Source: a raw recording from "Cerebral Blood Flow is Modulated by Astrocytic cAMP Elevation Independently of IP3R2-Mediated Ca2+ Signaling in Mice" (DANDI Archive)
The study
The authors ask whether a rise in cAMP in mouse cortical astrocytes, which wrap the brain's blood vessels, changes vessel diameter, and whether this needs calcium release through IP3 receptor type 2 (IP3R2). bPAC, a bacterial enzyme that makes cAMP under blue light, is expressed in astrocytes by AAV.

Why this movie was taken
It is one of a set of recordings of IP3R2 knockout and wild-type mice given the same light pulse; it was not chosen for what it shows. An awake male knockout, about 15 weeks old, is filmed over somatosensory cortex with a one-photon macroscope. Left: Pink Flamindo fluorescence in astrocytes, brighter as cAMP rises; vessels are dark, single cells unresolved. Right: smoothed brightness change from the first 18 s, from -13.2% (black) to +13.2% (white), mid-grey none. Blue light is on from 18.9 to 19.9 s; the even flash then is light leak. Each frame averages four raw frames (0.8 s per frame, 0 to 119.2 s), an excerpt of a longer recording. Blood volume, movement and bleaching also alter brightness; motion and bleaching are uncorrected. Scale not recorded; the view may be rotated or mirrored.

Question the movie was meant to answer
Does brightness over the tissue or the vessels change after the blue pulse in a mouse lacking IP3R2, and if so when, where and in which direction?

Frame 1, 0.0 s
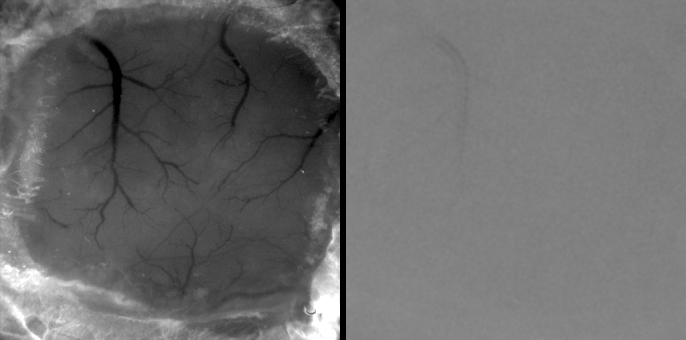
The astrocytes of this awake mouse's somatosensory cortex are near rest, 19 s before the light pulse. They fill the grey matter and wrap its vessels with endfeet, so a signal arising inside them can reach the vessel wall. Normally, receptors for transmitters such as noradrenaline or adenosine drive adenylyl cyclase to make astrocytic cAMP; here bPAC will make it directly when lit, bypassing those receptors. Pink Flamindo reports cAMP as a diffuse glow pooled from many cells, while haemoglobin absorbs light and leaves the surface vessels dark. The thick trunk gathering tapering branches is probably a pial vein, though flow direction is not visible.

This animal lacks IP3R2, the main channel releasing calcium from astrocyte stores, so the experiment asks whether cAMP can still alter vessel calibre without that release. A dilating vessel should darken along its course and edges as blood volume rises, and added blood could also mask a cAMP signal in the tissue.

For now the parenchyma matches its 18 s baseline almost everywhere, consistent with steady cAMP. Only the large trunk is slightly darker than its own average, which could reflect spontaneous fluctuation in blood volume or a small brain movement, and cannot be a response to bPAC light.

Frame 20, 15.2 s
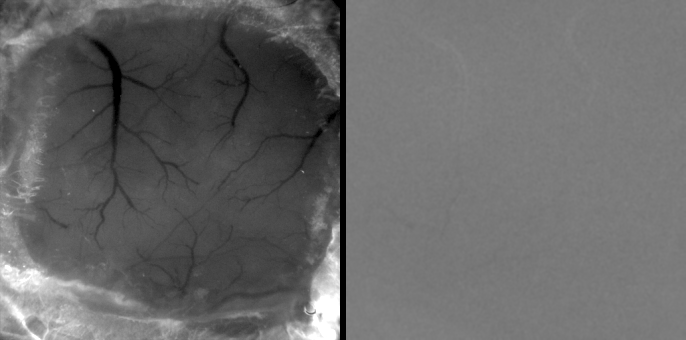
The cortex is still unstimulated, yet its surface vessels are not perfectly steady. Along the large trunk, the signal is slightly below baseline at 0 and 4.8 s, near it at 2.4 and 10.4 s, then rises above it at 12.8 s. It peaks at 13.6 to 14.4 s, about 2% above baseline and over 1 point above the tissue beside it, when side branches, a neighbouring vessel and the tree at the window's edge brighten too. By 15.2 s this has almost gone, leaving only faint traces along the vessels.

Brightening along a dark vessel would fit briefly less haemoglobin in the light path, through slight narrowing or lower blood volume shared by several vascular trees. In awake mice, such swings commonly follow arousal, body movement and vasomotion. The cortex also shifts very slightly against the surrounding window at 12.8 s, so movement probably accompanies the swing. No calibre change beyond a few per cent is resolved here.

The parenchyma drifts only marginally darker, so there is no sign of an astrocytic cAMP rise; bleaching could explain the drift. Because bPAC has not been lit, these transients set the background that any evoked vascular response must exceed or outlast.

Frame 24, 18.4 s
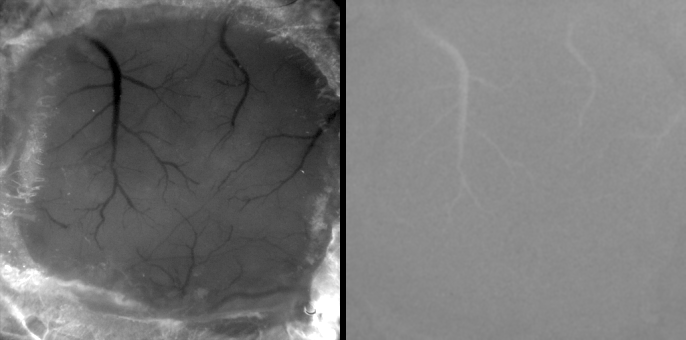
The surface vessels begin another spontaneous swing before bPAC is lit. The trunk is near baseline at 16.0 s and brightens along its course at 16.8 s while the neighbouring vessel is slightly darker. By 17.6 s both vessels, their side branches and the tree at the window's edge are brighter. This fits less haemoglobin in the light path, perhaps through slight narrowing or an arousal-linked drop in blood volume. The opposite signs at 16.8 s argue against a uniform change across all trees and leave room for a small brain shift; no narrowing is visible in the raw image.

At 18.4 s the parenchyma also brightens evenly within one frame. Averaging probably includes the start of the pulse at 18.9 s, so light leak is likelier than astrocytic cAMP. Added light would also exaggerate the percentage change in dark vessels, so their further rise is not clearly vascular. The pulse thus arrives on an already moving vascular baseline.

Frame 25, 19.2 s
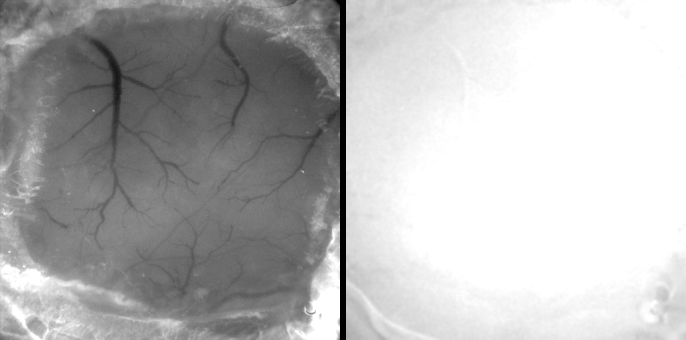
Blue light is now reaching the cortex, so astrocytes expressing bPAC are probably starting to convert ATP to cAMP. The enzyme's flavin-binding domain switches on within a fraction of a second and stays active for seconds after the light ends. In hippocampal neurons, a brief blue flash on bPAC drove a cAMP-gated current to its peak within 1.2 s, and the current then took about 10 s to halve (PMC8522238), so cAMP can both rise fast and persist after the pulse.

None of that can be read from this frame. The parenchyma, the dark vessels and the tissue outside the window all brighten within 0.8 s, too fast and too unselective for cAMP accumulating in astrocytes; this is light leak, and it supports the earlier reading of 18.4 s. The change saturates over much of the window but is weaker toward the large trunk, so bPAC may be driven unevenly, although a percentage change maps light dose only roughly.

The vessels keep their course with no obvious calibre change, but the leak hides any small one.

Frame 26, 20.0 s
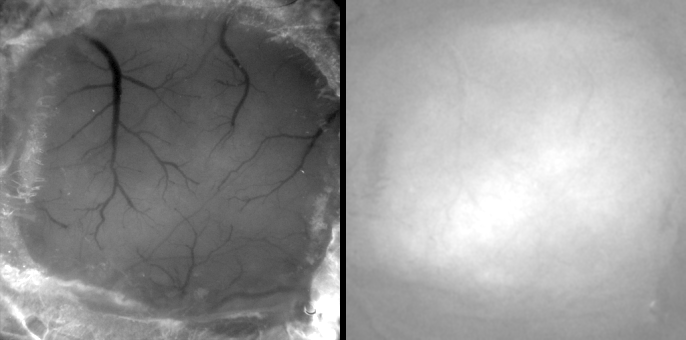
With the pulse over, the astrocytes are probably now holding more cAMP. Most of the all-over leak has gone: tissue outside the window is only about 3% above baseline, probably from the last of the pulse light, while the parenchyma is about 7% up near the trunk and 13% up in an elongated central patch that fades toward the window's edges. That confinement to cortex fits Pink Flamindo responding to cAMP already made by bPAC, which needs only ATP and light and so does not depend on IP3R2. The patch probably reflects where light dose and expression of both proteins are highest.

One frame cannot prove this. Blue light can directly brighten some red sensors built on the same protein, an artefact that would also be confined to expressing tissue. In R-GECO1 that state decays with a half-life under a second (PMC3586699), and in cultured cells blue light changed Pink Flamindo without bPAC very little (PMC5544736). A signal lasting many seconds would therefore favour cAMP.

The trunk and neighbouring vessel brighten slightly less than the tissue around them, as expected where blood covers the astrocytes. They are not below baseline and keep their calibre, so no dilation is evident yet.

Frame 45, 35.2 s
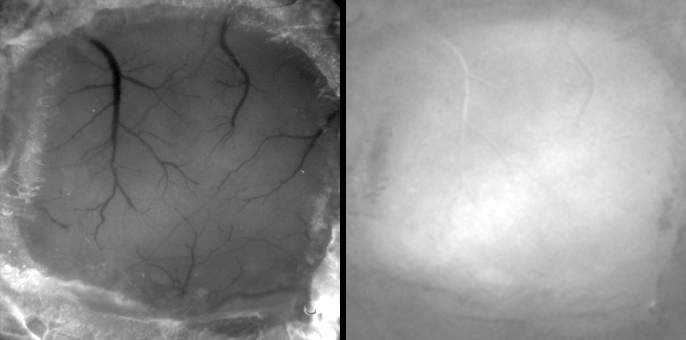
The astrocytes hold a raised Pink Flamindo signal for 15 s after the pulse, strongest in the same elongated central patch, where it stays about 12 to 14% above baseline. This is far longer than light leak or the sub-second photoactivation known for a related sensor, so it fits cAMP staying high, with slowly closing bPAC roughly balancing phosphodiesterases, all without IP3R2. There is little climb after 20.0 s, peaking near 24 to 26 s, but residual leak at 20.0 s may hide part of a rise, and a prompt plateau is what fast bPAC would give.

The vessels do not simply follow this plateau. From 21.6 s, and most at 22.4 s, all the trees stand out darker than the surrounding tissue, consistent with briefly more blood; this has mostly faded by 24.0 s and returns weakly from 27.2 to 28.8 s. The 22.4 s dip is sharper than any before the pulse, and a second recording of this mouse dips at the same delay, so it may be evoked. If so, bPAC need not be the cause: blue light alone can dilate cortical arterioles (PMC5290324), and a flash can arouse the mouse. Vessel widths stay within about 5% of their pre-pulse values, so no sustained dilation or constriction is resolved.

From 34.4 s the trunk is brighter than nearby cortex while its neighbour stays darker. The cortex shifts slightly against the window at the same moment, so movement probably contributes to this split.

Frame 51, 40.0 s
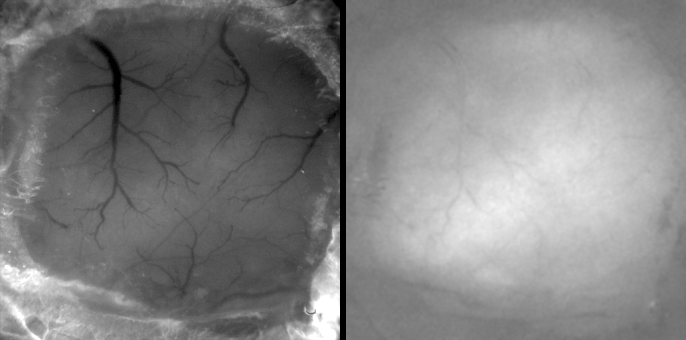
The cortical vessels complete another swing, from less absorption toward slightly more. At 36.0 s the trunk and its branches brighten together with the parenchyma, fitting a brief fall in haemoglobin. Both then fade over about 4 s. By 40.0 s the trunk's bright core is gone, thin dark lines flank its upper part and the distal branches are darker than nearby tissue. Darkening at both margins is what slight widening or refilling would give, but defocus could mimic it and no calibre change shows in the raw image. With similar swings before the pulse, this one cannot be assigned to bPAC.

The astrocytes keep a raised Pink Flamindo signal, though weaker and with a softer central patch. Phosphodiesterases may be starting to clear cAMP, but returning blood would also dim the tissue, and slight dimming outside the window suggests a non-astrocytic part. Adjacent bright and dark edges on the neighbouring vessel from 36.8 s favour movement in the split noted at 35.2 s.

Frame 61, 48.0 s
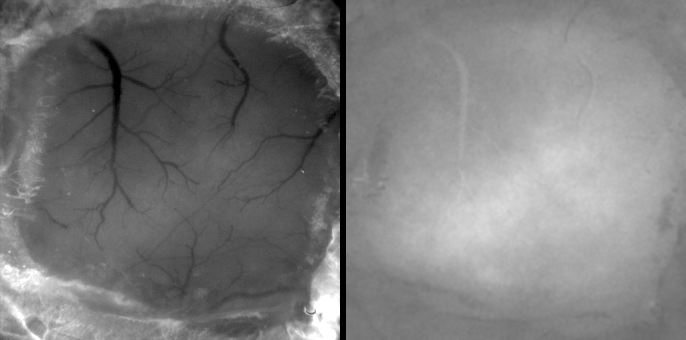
The astrocytes' Pink Flamindo signal is now declining, probably because phosphodiesterases are clearing cAMP faster than the closing bPAC makes it. The parenchyma dims gradually across 8 s by about 2 percentage points both in the central patch, from 10 to 8%, and around the trunk, from nearly 4 to 2%. The patch stays highest, as a cAMP pool that began larger there would, but equal absolute losses are not what one pool shrinking by the same fraction everywhere would give. Clearance may differ between regions, or a shared dimming may be added to it. Tissue outside the window dims only about 0.3 points over the same seconds, so that shared part is small, although parenchymal blood volume remains a possible contributor.

The vessels keep swinging on a faster schedule. Several trees darken together at 41.6 s, fitting briefly more blood, but this largely fades by 44.0 s. By 48.0 s the trunk is brighter than the cortex beside it, as in the swing before the pulse, while its neighbour carries adjacent bright and dark edges that point to movement. The raw vessels keep their calibre, so no lasting dilation or constriction accompanies the astrocytic signal.

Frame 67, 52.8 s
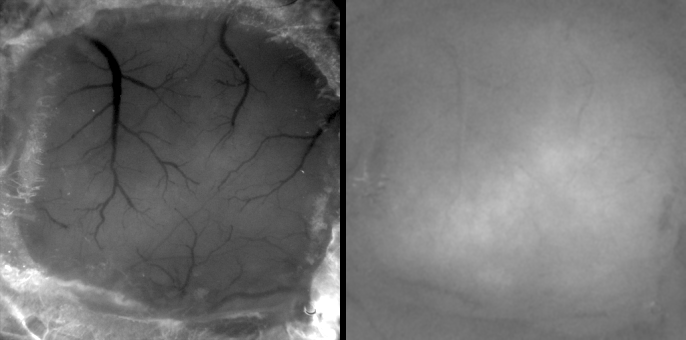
The cortical vessels complete another swing, this time with the large trunk and its neighbour in step at its peak. Both trees brighten together at 48.8 s, branches included, fitting briefly less haemoglobin in the light path. By 50.4 s the brightening has gone, and by 52.8 s the trunk carries only faint dark lines while its neighbour is slightly darker along one edge. The shared timing fits a common drop and return of blood volume, probably arousal-linked, better than movement alone. The swing resembles those before the pulse and no calibre change is resolved, so nothing ties it to bPAC.

The astrocytes' Pink Flamindo signal keeps falling but remains above baseline 33 s after the pulse, highest in the same central patch at about 5 to 6%. Much of this interval's dimming comes between 48.8 and 51.2 s, as the vessels lose their brightness, so returning blood probably adds to the slower cAMP clearance by phosphodiesterases. Tissue outside the window also dims by about 1 point by 52.8 s, against 2 to 3 points in the cortex, so bleaching or illumination takes part of the loss. Frame-to-frame loss therefore cannot be read as a clearance rate.

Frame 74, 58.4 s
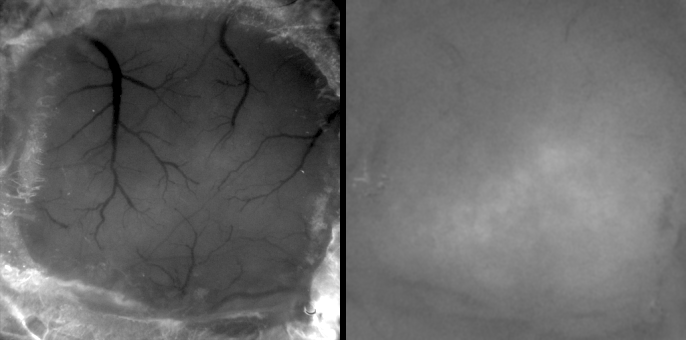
The astrocytes' Pink Flamindo signal keeps falling, unevenly across the cortex. Parenchyma around the large trunk is now almost 2% below its pre-pulse level, while the central patch stays 2 to 4% above baseline 38 s after the pulse, dimmer but in the same place. Phosphodiesterases clearing a pool that began larger in the patch would produce this pattern. The fall below baseline is not cAMP clearance alone: tissue beyond the window is now also 2 to 3% down, so bleaching or lamp drift shared by the whole field probably explains most of it. Measured against that falling background, the tissue around the trunk is close to rest and the patch still clearly raised.

The vessels make another brief swing. The trunk brightens at 53.6 s, is clearest at 54.4 to 55.2 s, largely fades by 56.0 s, flickers faintly and is gone by 57.6 s. Its neighbour is still darker at 53.6 s and then brightens only faintly, so the two share little, which favours local flow changes or movement over a large common blood-volume drop. By 58.4 s most vessels blend into nearby tissue, with no calibre change resolved.

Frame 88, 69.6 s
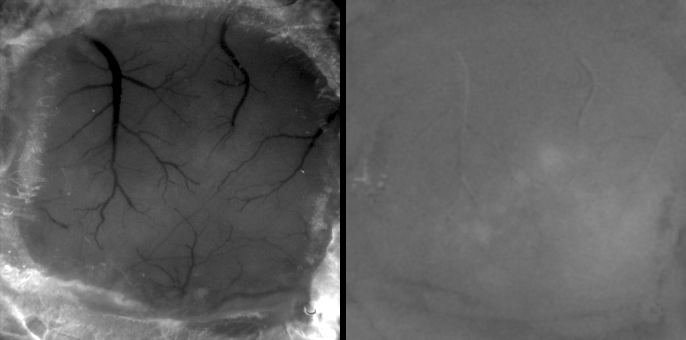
The cortical vessels brighten in two steps and hold the second longer than most earlier swings, apparently with less haemoglobin in the light path. The trunk flickers at 61.6 s and is back level with the cortex by 63.2 s. It then brightens within about 1.5 s, stays bright from 64.8 to 68.0 s with its branches, the neighbour and the edge tree, and loses most of this between 68.0 and 69.6 s. A brief constriction or fall in blood volume with fast onset and fast refilling would fit, probably arousal-linked. The parenchyma dims with the refilling, but tissue beyond the window dims too, so part of that drop is not vascular. Thin paired bright and dark edges left behind suggest slight movement. No calibre change is resolved, and nothing ties the swing to bPAC.

The astrocytes' Pink Flamindo signal has shrunk to a compact central spot, a weaker one, and a diffuse area toward the edge tree, all within the earlier elevated region. During the plateau the central spot was no brighter than the rest of the patch, yet it now stands about 2 points above the patch's other end. That points to cAMP lasting longer there, through slower clearance or more bPAC, rather than simply to a higher starting signal. Tissue around the trunk is about 3% below baseline, level with the tissue beyond the window, so bleaching or lamp drift now weighs on the signal.

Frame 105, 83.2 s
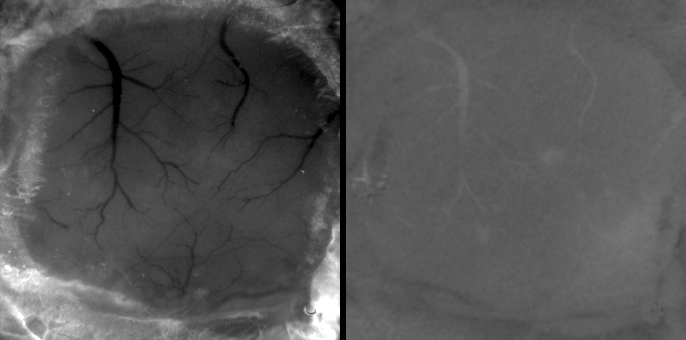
The cortical vessels stay fairly quiet and then make the strongest shared excursion since the pulse. The trunk and neighbour carry only faint traces from 72.0 to 76.8 s and nearly blend into the tissue by 78.4 s. Brightening starts at 80.0 s, and by 80.8 s every tree is bright along its full width, distal branches included; by 83.2 s about half of this has faded. The parenchyma and the tissue beyond the window brighten too, by 1 to 2%, so part of the change is shared light or movement. The vessels gain about twice as much as the tissue, more than added light on a slightly darker vessel would give, so less haemoglobin, perhaps through an arousal-linked constriction, still fits best. Most vessels measure a few per cent narrower at most, near the limit of what can be resolved, and their outlines do not broaden as defocus would make them. Coming a minute after the pulse and fading within seconds, the excursion is hard to tie to bPAC.

The astrocytes' Pink Flamindo signal keeps shrinking: the compact central spot dims but holds its place, while the weaker spot and the diffuse area toward the edge tree fade. This fits phosphodiesterases clearing the last raised cAMP. Surrounding cortex and tissue beyond the window are both about 4% below baseline, so a field-wide loss, bleaching or lamp drift, lies under it.

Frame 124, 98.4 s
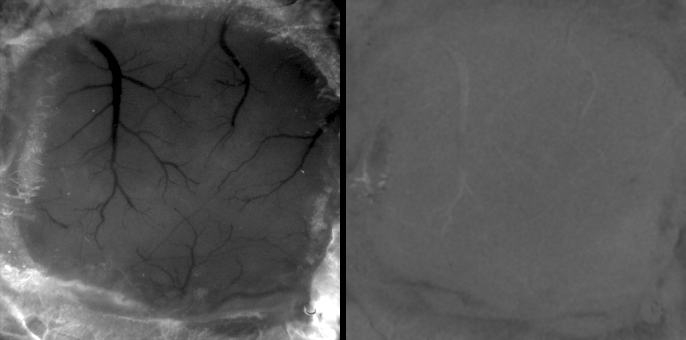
The astrocytes lose the last compact trace of their evoked Pink Flamindo signal. The central spot weakens from 85.6 s and all but blends into its surroundings by 98.4 s, nearly 80 s after the pulse; the weaker spot is lost too. This fits bPAC having closed and phosphodiesterases having returned cAMP near rest. With the parenchyma and tissue beyond the window both about 4% below baseline, bleaching or lamp drift probably now dominates absolute brightness, so complete clearance cannot be shown.

The diffuse area near the edge tree outlasts the spot, but its lead over the rest of the cortex halves, from about 2 points to 1. A lead left by weaker bleaching near the edge should grow with time rather than shrink, so slowly clearing cAMP remains the better explanation for this region.

The vessels swing twice more. Their brightening persists at 85.6 s, is largely gone by 88.0 s, then returns across several trees at 96.0 to 96.8 s and fades again. Brief changes in haemoglobin or small movements could explain this; calibre stays unchanged and no sustained vascular response to bPAC emerges.

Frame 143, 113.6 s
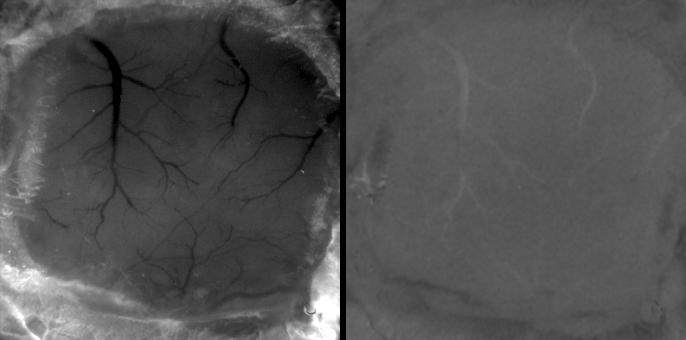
The vessels make a run of brief shared swings, more than 80 s after the pulse. The trunk, its neighbour and the edge tree brighten together to a short peak at 103.2 s, side branches included, and lose most of it within 1.6 s. Weaker brightenings follow at 105.6 to 108.0 s and 112.8 to 113.6 s, with the trunk almost level with the cortex at 110.4 s. The cortical vessels do not shift sideways at 103.2 s and their outlines do not consistently broaden, which argues against movement in the plane and against defocus; a brief haemoglobin drop, perhaps arousal-linked, remains plausible. Parenchyma and tissue beyond the window brighten by about 1% at the same moment, however, so a light change probably adds to it.

Because the trunk returns almost to the brightness of the dimmed cortex between swings, its late contrast comes and goes and should not be read as lasting constriction. Calibre is unchanged within a few per cent.

The astrocytes show no renewed Pink Flamindo signal. The central spot stays lost and the diffuse area near the edge tree nearly merges with its surroundings, consistent with cAMP near rest, although below-baseline tissue prevents proof.

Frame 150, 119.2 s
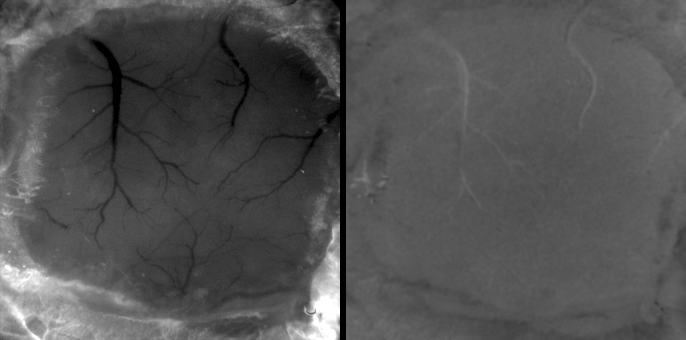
The surface vessels make one more shared swing, nearly 100 s after the pulse, and it is the largest of the recording. The trunk and neighbour almost blend into the cortex at 114.4 to 115.2 s, brighten from 116.0 s with the edge tree and fine branches to a peak at 117.6 s, when the trunk briefly exceeds its pre-pulse brightness, and have partly faded by 119.2 s. A short fall in haemoglobin, perhaps arousal-linked, would do this. The trunk and most branches lose 10 to 20% of their contrast without broadening, several measuring a few per cent narrower, so defocus is unlikely. The cortex also shifts slightly at 116.0 s while the marks beside the window hold still, as when an awake mouse moves and its brain slides beneath the window, and the parenchyma and surrounding tissue brighten by 1 to 3%, so movement and light contribute.

The astrocytes show no renewed local Pink Flamindo signal, and tissue stays below baseline.

Overall, the knockout's astrocytes gave a prompt signal consistent with bPAC-made cAMP, fading over about a minute, while vessels showed only reversible swings, mostly like those before the pulse. The brief darkening at 22.4 s may have been evoked, though not necessarily by cAMP, and a small calibre change could be hidden; whether IP3R2 loss matters needs the wild-type comparison.

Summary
Cortical astrocytes carry bPAC, which turns a blue pulse into cAMP without receptors or IP3R2, and Pink Flamindo, which reports that cAMP; their endfeet on vessels could pass a signal to the wall. Before the pulse the parenchyma was steady, but the vessels already brightened briefly at 13 to 14 s and at 17.6 s. Light leak covered the field from 18.4 to 19.2 s. By 20.0 s most of it had gone and the cortex stayed bright, 13% up in an elongated central patch. This fits rapid cAMP production, since direct photoactivation of a related sensor lasts about a second (PMC3586699). The signal held to about 36 s, was down to 8% in the patch by 48 s, and shrank to a compact spot by 69.6 s that was all but lost by 98.4 s, probably as phosphodiesterases cleared cAMP. Bleaching or lamp drift took cortex and surrounding tissue alike 4 to 5% below baseline. The vessels kept swinging throughout, with shared brightenings at 80.8, 103.2 and 117.6 s. Measured vessel widths stayed within about 5% in the 15 s after the pulse.

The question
The movie answers this partly. For tissue, yes: brightness rose after the pulse, largely free of leak at 20.0 s, strongest centrally, still raised at 48.0 s, and nearly confined to spots and a diffuse area near the edge tree by 69.6 s. For vessels, no sustained change in either direction could be tied to the pulse. All trees darkened briefly at 22.4 s, more sharply than at any time before the light, and a second recording of this mouse dips at the same delay. That fits a small, short rise in blood that may be evoked, but light alone or arousal could cause it and no widening was resolved. Later swings, darker at 41.6 s and brighter up to 117.6 s, resemble those before the light in being brief and reversible. A dilation of a few per cent could be hidden, and IP3R2's role needs a systematic wild-type comparison with measured diameters.

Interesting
1. A compact central spot, with a weaker companion, outlasted the surrounding signal by tens of seconds. It was no brighter than the rest of the patch at the plateau, and the same spot lingers in a second recording of this mouse, so it is a stable property of that tissue. Slower cAMP clearance or more bPAC, perhaps at a virus injection site, could explain it. The persistence is clear, the cause a guess. Histology for both proteins and a phosphodiesterase inhibitor would separate these.

2. The signal was near its plateau in the first frame after the pulse, with little later climb. Residual leak in that frame may hide some rise. Fast bPAC could give this shape: a cAMP-gated current in neurons peaked within 1.2 s of a flash (PMC8522238). Direct brightening by blue light is a weaker explanation, because cells with Pink Flamindo alone barely responded (PMC5544736). I am fairly sure of the shape, less of the cause. Sensor-only mice, a cAMP-insensitive Pink Flamindo and graded light doses would test it.

3. Separate vessel trees often brightened together for seconds, before and after the pulse. Most outlines did not broaden, which argues against defocus, but several swings came with a slight shift of the cortex, so body movement is likely. In other mice, running brings an early haemoglobin decrease in the large cerebral veins (PMC11931294), which could do this. Confidence is moderate. Pupil and movement tracking, with a haemoglobin reflectance channel and labelled plasma, would decide.

